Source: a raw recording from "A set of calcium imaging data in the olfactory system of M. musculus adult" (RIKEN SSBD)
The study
The authors use in vivo two-photon GCaMP imaging in adult mice to record from several stages of the olfactory system, comparing activity during nasal airflow (natural breathing, artificial sniffing or continuous flow) and during odors at several dilutions.

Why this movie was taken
It is one of many trials pairing an odor with an airflow pattern. Here the odor is 'Hex' (hexanoic acid or hexanal) 1:100 with continuous airflow instead of sniff pulses, both inferred from file labels; the odor itself may be pulsed. The target is mitral/tufted cells in the olfactory bulb, probably dendrites in glomeruli (inferred). GCaMP variant and mouse genotype are not given. Both panels show the same 509 x 24 µm strip. Top, gray: fluorescence, lightly smoothed. Bottom: dF/F against the mean of 47-52 s, blurred by 4 µm; black no change, red +30%, yellow +80%, white +150% or more, blue -25%, cyan -50%. 207 frames, 0.106 s apart, each averaging 3 scans, cover 47.0-68.8 s of a 76 s recording. Stimulus times are not recorded; odor onset near 54 s is only inferred from sampled trials of the series. No motion or bleaching correction, so shifts in position or focus can mimic signal. The trial was not chosen for what it shows and may be uneventful.

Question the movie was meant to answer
Does calcium in this strip change around odor delivery under continuous airflow, and if so where, when and in which direction?

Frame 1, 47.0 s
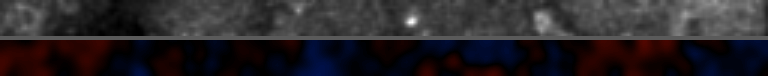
The strip probably crosses several olfactory bulb glomeruli, where GCaMP reports calcium in the dendritic tufts of mitral and tufted cells. In the mouse, sensory neurons sharing one odorant receptor converge on a glomerulus and release glutamate onto these tufts. Synaptic currents and spikes, including those travelling back from the soma, then let calcium in. Periglomerular and short-axon cells inhibit the same circuit, so an odor can excite some glomeruli and suppress others. Sniffing normally packages this input into bursts, and airflow alone can drive some sensory neurons mechanically. Continuous flow removes the sniff-paced movement of air, although the odor itself may still come in pulses, and the trial tests whether the hexyl odor changes calcium, and in which glomeruli.

The tissue now appears to be near rest, about 7 s before the inferred odor onset. Finely textured, dim neuropil fills most of the strip, interrupted by a dark gap roughly 40 µm wide that could be a vessel or unlabelled tissue between glomeruli. A compact bright profile under 10 µm across may be a small soma or a thick dendrite cut crosswise; its resting brightness could mean high expression rather than activity. Departures from baseline are weak, patchy and of both signs, consistent with ongoing activity, noise or slight movement, and no glomerulus-sized domain stands out as strongly active.

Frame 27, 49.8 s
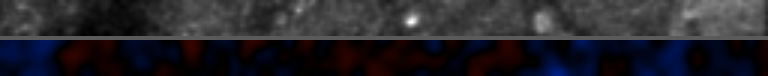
The glomerular tissue stays at its pre-odor baseline, and no domain enters a sustained active or suppressed state. Its calcium signal fluctuates around rest. At 47.4-47.5 s, neuropil between the compact bright profile and the larger bright body beyond it rises briefly by about 10-15% and is back at rest by 47.7 s. The brighter neuropil at the far end dips by about 10% at 48.0 s and has recovered by 48.4 s.

These swings are about two to three times the ordinary fluctuation of each domain, too small to call responses. Their spread over tens of micrometres could still reflect spontaneous synaptic drive shared by dendrites within a glomerulus. None repeats in a sniff-like rhythm: with periodic airflow and no odor yet, the far-end neuropil and the tissue across the dark gap of this same strip swing by 16-21% every 0.6 s, whereas here that rhythm is below about 2.5%. The air therefore seems to arrive without strong pulses at that rate. The cell profiles hold their lateral positions, though small focus changes remain possible, and the compact profile stays steadily bright, favoring high resting fluorescence over a passing calcium event.

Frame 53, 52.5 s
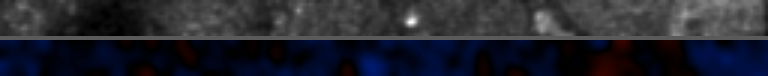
A narrow structure bordering the brighter neuropil at the far end may have a brief spontaneous calcium event. The band, about 15-20 µm wide, is 10-15% below baseline at 51.1-51.3 s, rises to about 20% above it at 51.6 s, is only weakly raised at 52.1 s and is near rest by 52.5 s. Its signal follows an elongated profile already visible in the tissue, which could be a thick dendrite or a juxtaglomerular cell process. A short spike burst could open voltage-gated calcium channels and produce such a transient, but the band often fluctuates together with the far-end neuropil beside it, and this rise is less than three times its usual scatter.

The larger bright body's tapering extension brightens and dims by about 10-15% along with the body itself, while neither moves measurably sideways. That could be calcium in this cell, or a slight shift in depth. The extension is brighter at 50.2 and 51.1 s without the band brightening, so movement is a weaker explanation for the band's event.

The event precedes the inferred odor onset. The rest of the neuropil only fluctuates around baseline.

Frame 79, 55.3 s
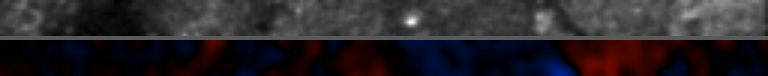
Single patches of neuropil brighten briefly and separately, which looks more like spontaneous activity, probably shared by the dendrites within each glomerulus, than an odor response. At 52.9 s, before the inferred odor onset, calcium rises by about 10-15% between the compact bright profile and the larger bright body, stopping sharply at the body's dark border. Only a trace remains at 53.5 s and it is gone by 54.3 s. This patch also rose by a similar amount at 47.4 s; shared glutamate input or dendritic coupling could make it recur.

At 55.3 s, the neighbouring patch beyond the larger body rises by about 8-13%, having been slightly below baseline at 54.8 s. That could begin an odor response, but its size and single appearance do not separate it from spontaneous events. The body's tapering extension is about 10% dimmer than at rest, from lower calcium or slight movement, yet it was at least as faint at 54.7 s without this rise. The far-end neuropil reverses sign repeatedly, giving no sustained suppression.

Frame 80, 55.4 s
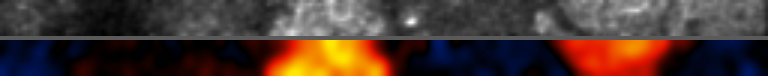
Two glomeruli switch on almost together, the first strong response in this trial. Calcium in an approximately 80 µm domain next to the compact bright profile goes from near rest to about 60%, locally near 80%, above baseline within one 0.1 s frame. A similarly wide domain beyond the larger bright body, already up by roughly 10% at 55.3 s, now reaches about 35%, locally near 55%. That small earlier rise was probably this response starting, so this glomerulus may lead by a fraction of a frame.

Such a fast, domain-wide rise fits synchronous glutamate release from converging sensory axons, driving mitral/tufted tufts to depolarise and spike. The timing suggests odor arrival. In another trial with this odor and airflow the same two glomeruli lead, whereas ethyl hexanoate under the same airflow leaves the second almost silent, so a change in flow alone is a poor explanation. The sharp limits probably mark glomerular borders. Neuropil between the two, including the patch active at 52.9 s, stays near baseline, too weakly changed to claim inhibition. The compact profile holds its position and brightness, so movement is an unlikely cause.

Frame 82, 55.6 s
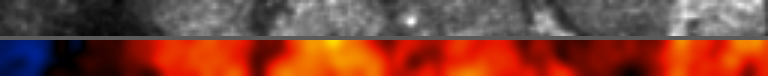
The odor-timed response now spreads to more glomeruli in sequence, while the first two are already falling. At 55.5 s, the far-end neuropil and its narrow bordering band rise, as does the domain between the dark gap and the first strong glomerulus, more weakly. By 55.6 s these reach about 35-45%, and the patch between the compact bright profile and the larger body joins at about 35%, so it was late rather than unresponsive. The larger body and its tapering extension rise too, by about 20-30%, as a juxtaglomerular cell with its dendrite might. The staggered onsets probably reflect differences in receptor sensitivity and local inhibition.

The first glomerulus peaks near 70% at 55.5 s and eases to about 50%. The domain beyond the larger body falls from about 35% to 15% in 0.2 s. So quick a fall suggests that input was brief or cut short by periglomerular inhibition. Glomerular borders hold position, so sideways movement cannot explain the sequence. Tissue on the other side of the dark gap is falling steadily, already about 10% below baseline, as if the odor were suppressing its resting activity.

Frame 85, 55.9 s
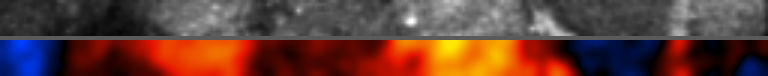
The response changes hands between glomeruli: the early ones fall to a trough while the later ones reach their peaks. Calcium in the patch between the compact bright profile and the larger body climbs from about 35% to 60-70% above baseline by 55.8 s and holds there. The domain beside the dark gap peaks at about 50% around 55.7-55.8 s, then begins to ease. The larger body's extension rises with the late patch, to about 45-50%, so this cell responds as well. Meanwhile the first strong glomerulus drops to about 10%, and the far-end neuropil falls from about 35% to baseline in 0.3 s, leaving its bordering band still raised by about 20%.

The late patch nearly matches the first glomerulus's peak, so it is delayed rather than weakly driven. Latency could come from receptor kinetics or a differing balance of excitation and inhibition. The domain beyond the body only dips to about 5% below baseline, too little to claim inhibition. Tissue across the dark gap keeps sinking, to nearly 20% below baseline, while its neighbours rise and fall, which fits local suppression better than a uniform focus change.

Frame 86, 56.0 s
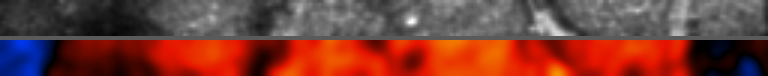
The two glomeruli that led the response fire again together, so the response comes in bursts separated by a trough. Calcium in the domain beyond the larger bright body jumps from about 5% below baseline to 30-40% above it in one frame, while the first strong glomerulus climbs from about 10% to 35-45%. Both first rose at about 55.4 s, giving an interval near 0.6 s. Meanwhile the late patch falls from about 60% to 40-50%, the domain beside the dark gap holds near 30-40%, and the far-end neuropil stays near baseline.

The same pair leading twice suggests a shared rhythm with glomerulus-specific delays. It could come from pulsed odor, residual breathing-linked input, or rhythmic bursting of external tufted cells shaped by periglomerular inhibition; two bursts cannot decide. The larger body's extension stays raised by about 50% without repeating the dip of the leading pair, so it probably carries its own calcium signal. Movement would not easily raise two separated glomeruli while lowering the one between them.

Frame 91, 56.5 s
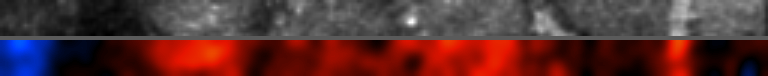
The glomeruli repeat their response in nearly the same order, which strengthens the case for a shared rhythm. The first strong glomerulus peaks at about 70%, locally near 90%, above baseline at 56.1-56.2 s, roughly 0.6 s after its first peak. The domain beyond the larger body reaches about 50% at 56.1 s, then falls almost to baseline by 56.4 s. Far-end neuropil and its bordering band rise together, but the band peaks higher, near 60%, and stays raised at 56.5 s after the neuropil has recovered. It may therefore belong to a separate cell or process with slower calcium clearance.

The domain beside the dark gap peaks around 56.3 s. The late patch bottoms near 20% at 56.2-56.3 s and turns up again, so far weakly. Preserved delays fit recurring sensory input filtered differently by each glomerulus, though coupled intrinsic bursting remains possible. Tissue across the dark gap has settled about 20% below baseline without following the rhythm. Other trials with this odor show the same fall at odor onset, so sustained suppression is more likely than a focus shift. Mitral/tufted suppression usually accompanies reduced glutamate input to the tuft (PMC8059884).

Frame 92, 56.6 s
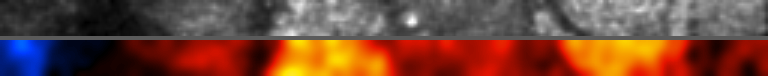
The leading pair of glomeruli fires a third time, so the response now has two successive intervals of about 0.6 s, roughly 1.7 Hz. In one frame, calcium in the first strong glomerulus climbs from about 15% to 60-75% above baseline, and the domain beyond the larger body from about 5% to 60-70%. In slice work, external tufted cells burst together within a glomerulus but not usually between glomeruli, so this joint timing favors a shared input, such as odor pulses or residual breathing-linked flow, over separate intrinsic bursting.

The lagging domains are still low or easing: the one beside the dark gap drops to about 20%, and the bordering band stays near 25-30% before its own next rise. The late patch reached only about 25% before easing, well under half its first peak, perhaps from accumulating inhibition or adaptation. The larger body and its extension fade from their onset peak to about 10-20%, so this cell adapts too. The compact profile keeps its position, arguing against movement causing the burst.

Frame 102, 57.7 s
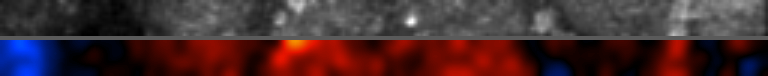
The leading glomeruli fire a fourth burst, but the response is becoming unequal: the leaders gain while later ones weaken. After falling to about 25% by 57.2 s, calcium in the first strong glomerulus reaches about 90%, locally 110%, above baseline at 57.4 s, matching its third peak and above the first two, near 70%. The domain beyond the larger body grows with every burst so far, from about 37% to 47%, 58% and now 67%, then returns to baseline by 57.7 s. The interval stays near 0.6 s, favoring continued shared pacing.

The domain beside the dark gap follows the third burst at about 33% but the fourth at only 23%. The late patch recovers to about 35% at 56.9-57.1 s, yet stays near 17% at 57.7 s, when another delayed peak was due. Glutamate input to mitral/tufted tufts can adapt in some glomeruli and facilitate in others over successive inhalations of one odor (PMC8059884), so the divergence may begin with input; lateral inhibition could add to it.

A bright profile at the first glomerulus's edge stays near 50% as its neuropil falls, probably a juxtaglomerular cell or thick dendrite clearing calcium more slowly.

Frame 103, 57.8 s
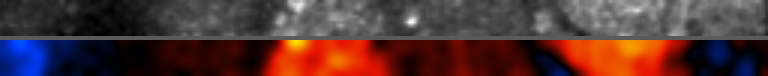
The leading pair of glomeruli fires a fifth burst, about 2.4 s after the first, so the shared rhythm has held near 0.6 s for four intervals. Within one frame, calcium in the domain beyond the larger body jumps from near baseline to 45-60% above it, while the first strong glomerulus climbs from about 20% to 35-50%. The retained calcium in the first glomerulus suggests overlapping bursts; its neighbour empties and refills each cycle.

The lagging tissue again moves the other way: the late patch drops from about 17% to 10%, the bordering band eases to about 13%, and the domain beside the dark gap fades to 5%. The late patch's fourth delayed peak therefore stayed small.

Because the domain beyond the body still fires as strongly as in earlier bursts, a general loss of odor input is unlikely. The weakening is glomerulus-specific, probably from lateral inhibition or adaptation of particular receptors. The larger body and its extension have settled at or just below rest, so that cell's onset response is over, while tissue across the dark gap stays about 20% below baseline.

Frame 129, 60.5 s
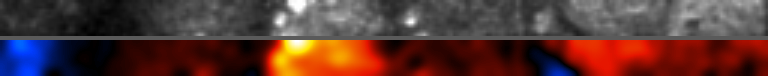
The glomeruli keep bursting about 5 s into the response, now for a ninth cycle, so input has neither stopped nor merged into steady activation. The first strong glomerulus peaks near 90% above baseline at 59.2 s, and the domain beyond the larger body has grown to about 80%, twice its first peak. Both fall by 60.1 s, to roughly 20% and 10%, then rise again. Similar patterns recur 1.8 s apart (57.8 and 59.6 s, 58.2 and 60.1 s), as expected after three 0.6 s cycles. The spacing matches the 0.6 s artificial-sniff cycle of companion trials, yet no such rhythm preceded the odor here, so odor pulsed by the apparatus is the likeliest pacemaker.

The domain beside the dark gap continues to weaken, from about 12% at 58.2 s to slightly below baseline at the matching 60.1 s. The late patch still reaches about 24%, so its earlier decline has levelled off rather than ending in silence. Glomerulus-specific adaptation or inhibition could explain the divergence.

The bright profile bordering the first glomerulus reaches about 150% at 59.2 s and keeps about 65% at 60.1 s, probably because bursts arrive before its calcium clears. Tissue across the dark gap holds about 20% below baseline and its usual fluctuations have almost vanished, as expected if its activity is suppressed.

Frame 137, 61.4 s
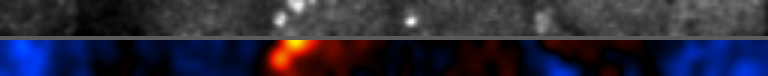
The leading glomeruli fire one of their strongest shared bursts, the tenth, then empty more completely than in recent troughs. Between 60.7 and 60.9 s, calcium in the first strong glomerulus rises from about 30% to 75% above baseline and peaks near 90% at 61.0 s. The domain beyond the larger body jumps from about 12% to 85%, its highest peak, so it has facilitated rather than adapted.

The fall is fast in both: by 61.4 s the first is near 10% and the second near baseline, with no new burst yet. The late patch stays near baseline where a delayed peak was due, and the domain beside the dark gap reaches only about 9% before dipping, so weakening of lagging glomeruli resumes. The far-end neuropil rises to 22%, then drops to about 13% below baseline, probably through inhibition or reduced drive.

Two compact profiles at the first glomerulus's edge retain about 45-70%, favoring separate slow-clearing juxtaglomerular cells or thick dendrites. Tissue across the dark gap stays about 20% below baseline. The deeper trough could mean input is ending, but the next burst is only now due.

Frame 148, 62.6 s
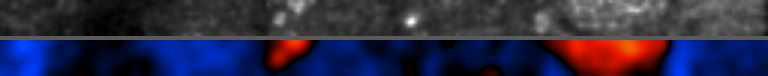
The shared burst rhythm stops, and then one of the leading glomeruli becomes active without its partner. The burst due near 61.5 s never comes, after ten bursts. By 61.8-62.1 s, the first strong glomerulus has settled about 5% below baseline, the domain beyond the larger body nearly 15% below, and the domain beside the dark gap about 16% below. Two other continuous-flow trials, one with this odor, also give ten bursts, so the odor probably stopped after about 6 s, though offset time is unrecorded. The undershoots repeat with this odor, which favors lost drive or lasting inhibition over bleaching or defocus. Tissue across the gap is still about 20% below rest.

The two compact profiles at the first glomerulus's edge fade from 45-70% to about 15-35%, falling more slowly than its neuropil once bursts stop replenishing them.

From 62.3 s, calcium in the domain beyond the body recovers patchily, and by 62.6 s stands about 25%, locally 45%, above baseline up to its sharp border. The first glomerulus stays silent. This recurs with the same odor but not as a lasting rise with ethyl hexanoate, so an off-response or lingering odor at sensitive receptors is likely; some juxtaglomerular neurons respond to odor offset (PMC3578271).

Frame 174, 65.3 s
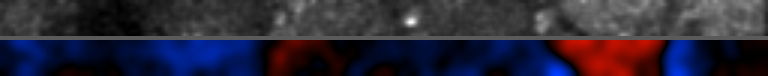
One glomerulus now holds a prolonged after-response while its former partner stays quiet. Calcium in the domain beyond the larger bright body remains about 20-30% above baseline through 63.5 s, sags to about 10% at 64.9 s and returns to 20% at 65.3 s. It never empties as it did between bursts, so this is closer to a plateau, raised for about 3 s, with small ripples partly shared by the far-end neuropil. That weakens the case for intrinsic bursting and favours lingering odor at sensitive receptors or an off-response sustained by dendritic glutamate. The bordering band reads about 15-25% below baseline and swings with the far-end neuropil, and the larger body's extension is about 20% low; lateral inhibition or a small depth shift could explain either.

The suppressed tissue across the dark gap recovers from about 20% to 8% below baseline over 3 s, as its resting activity returns. The domain beside the gap climbs back more slowly, to about 11% below.

The two compact profiles at the first glomerulus's edge decay from about 15-35% to 10%, a small slow tail. Weak elevation reaches into adjoining neuropil at 65.3 s, too little to call renewed firing. Far-end neuropil swings between near baseline and about 17% below, so steady suppression there is not shown.

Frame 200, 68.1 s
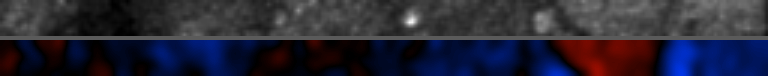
The tissue drifts back toward rest without any further shared burst, leaving one glomerulus with a weak, lingering elevation. Calcium in the domain beyond the larger bright body, still near 20% above baseline at 65.8-65.9 s, falls to about 6% at 66.3 s, then wavers around 5-13% through 68.1 s. Residual odor or slow glutamatergic drive could sustain it.

The dips on its borders stay near 15-20% below baseline whether the domain is high or low. Lateral inhibition driven by the domain should probably weaken as it declines, so lasting loss of resting calcium in the border cell and band, or a slight depth shift there, fits better; the movie does not separate these. The far-end neuropil dips to about 16% below baseline at 66.3 s and partly recovers, again without steady suppression.

Slow-clearing profiles at the first glomerulus's edge fade to about 5% or less. Tissue across the dark gap completes its recovery to near rest, about 6 s after the bursts ended. The domain beside the gap is recovering more slowly, from about 11% to 7% below baseline, which fits waning inhibition or returning drive rather than bleaching.

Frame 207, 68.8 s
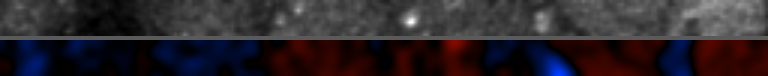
The tissue ends the recording with weak, local fluctuations, much like those before odor, and no strong shared burst returns. Far-end neuropil recovers from about 10% below baseline to near rest by 68.3 s, then rises to about 7-10% above it at 68.8 s, again arguing against lasting suppression. The first strong glomerulus rises by about 6% at 68.3-68.4 s, subsides, and lifts weakly again at 68.8 s with parts of the late patch. Two such small rises are within the range of spontaneous input.

Calcium in the domain beyond the larger body reaches about 14% at 68.5-68.6 s, then sags to about 5%, so its residual elevation is nearly spent. The larger body's extension stays about 20% low regardless, from lower resting calcium or a lasting depth shift. The domain beside the dark gap is back to within 5% of rest.

Overall, calcium did change: glomeruli gave ten bursts near 1.7 Hz from about 55.4 to 61 s, with glomerulus-specific delays, weakening and growth, one after-response, and tissue across the gap suppressed throughout. Odor is the likely driver, and odor pulsed by the apparatus the likeliest pacemaker, but neither was recorded.

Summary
In each olfactory bulb glomerulus, sensory axons sharing one receptor excite mitral/tufted dendrites, while local interneurons can limit that drive. GCaMP reports the resulting calcium in what are probably dendritic tufts. From 47 to about 55 s the strip stayed near rest, with brief local rises of 10-20% at 47.4, 51.6 and 52.9 s.

At 55.3-55.4 s two separated glomeruli switched on almost together, one reaching about 60% above baseline and the other about 35%. Neighbouring domains and a juxtaglomerular cell followed within about 0.1-0.4 s. The leading pair gave ten bursts, one every 0.6 s (near 1.7 Hz), until about 61 s. Their peaks grew, from about 70% to 90% and from 37% to 84%, while the domain beside the dark gap and the late patch weakened. Tissue across the gap fell at odor onset and stayed about 20% below baseline throughout.

By 61.8-62.1 s both leaders had fallen below baseline. The domain beyond the larger body then rose alone from 62.3 s, stayed 20-30% up for about 3 s and faded to 5-15%. Tissue across the gap recovered over about 6 s. No strong shared burst returned by 68.8 s.

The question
Calcium changes clearly: upward in most domains, downward in one. The frames at 47.0 and 55.4 s contrast rest with the first response in two glomeruli; 56.6 s shows their third burst, with lagging domains also raised and tissue across the gap suppressed. At 61.4 s the leaders have nearly emptied, leaving bright edge profiles, and at 68.8 s only weak, mixed changes remain.

The sustained decrease across the gap and the later undershoot beside it recur in other trials of this odor, and lateral drift stayed below half a micrometre, so they are probably real suppression. The low band and dark border late in the trial are less secure, as a slight depth shift could contribute. The compact profile's stable position argues against movement causing the bursts.

Attribution to odor rests on timing and on comparison: another trial with this odor repeats the pattern, while ethyl hexanoate under the same airflow drives the late patch hardest and barely excites the domain beyond the larger body. Stimulus times and a no-odor control are still missing.

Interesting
1. Glomeruli burst near 1.7 Hz despite continuous airflow. The rhythm is absent before odor, lasts ten cycles and matches the 0.6 s artificial-sniff period of companion trials, so pulsed odor is the likeliest source; residual breathing or central drive is less likely. I am confident in the rhythm, less so in its source. Recording odor concentration, nasal flow and respiration, with a steady-odor trial, would settle it.

2. Glomeruli kept different delays and diverged: leaders grew while lagging ones weakened. Glutamate input to mitral/tufted tufts can facilitate or adapt over repeated inhalations (PMC8059884), so this may begin with input; lateral inhibition could add to it. I am confident of the pattern, less so of the cause. Glutamate imaging with local GABA receptor block would separate them.

3. One domain was silenced for the whole odor and another rose alone after it. With periodic airflow, the silenced tissue follows the air rhythm before odor, so it may be an airflow-driven glomerulus suppressed by odor. The later rise could be an off-response or lingering odor. Both recur across trials, so I am fairly sure of the signals but not of their circuits. Varying odor duration with measured offset, while imaging axon terminals, would test this.

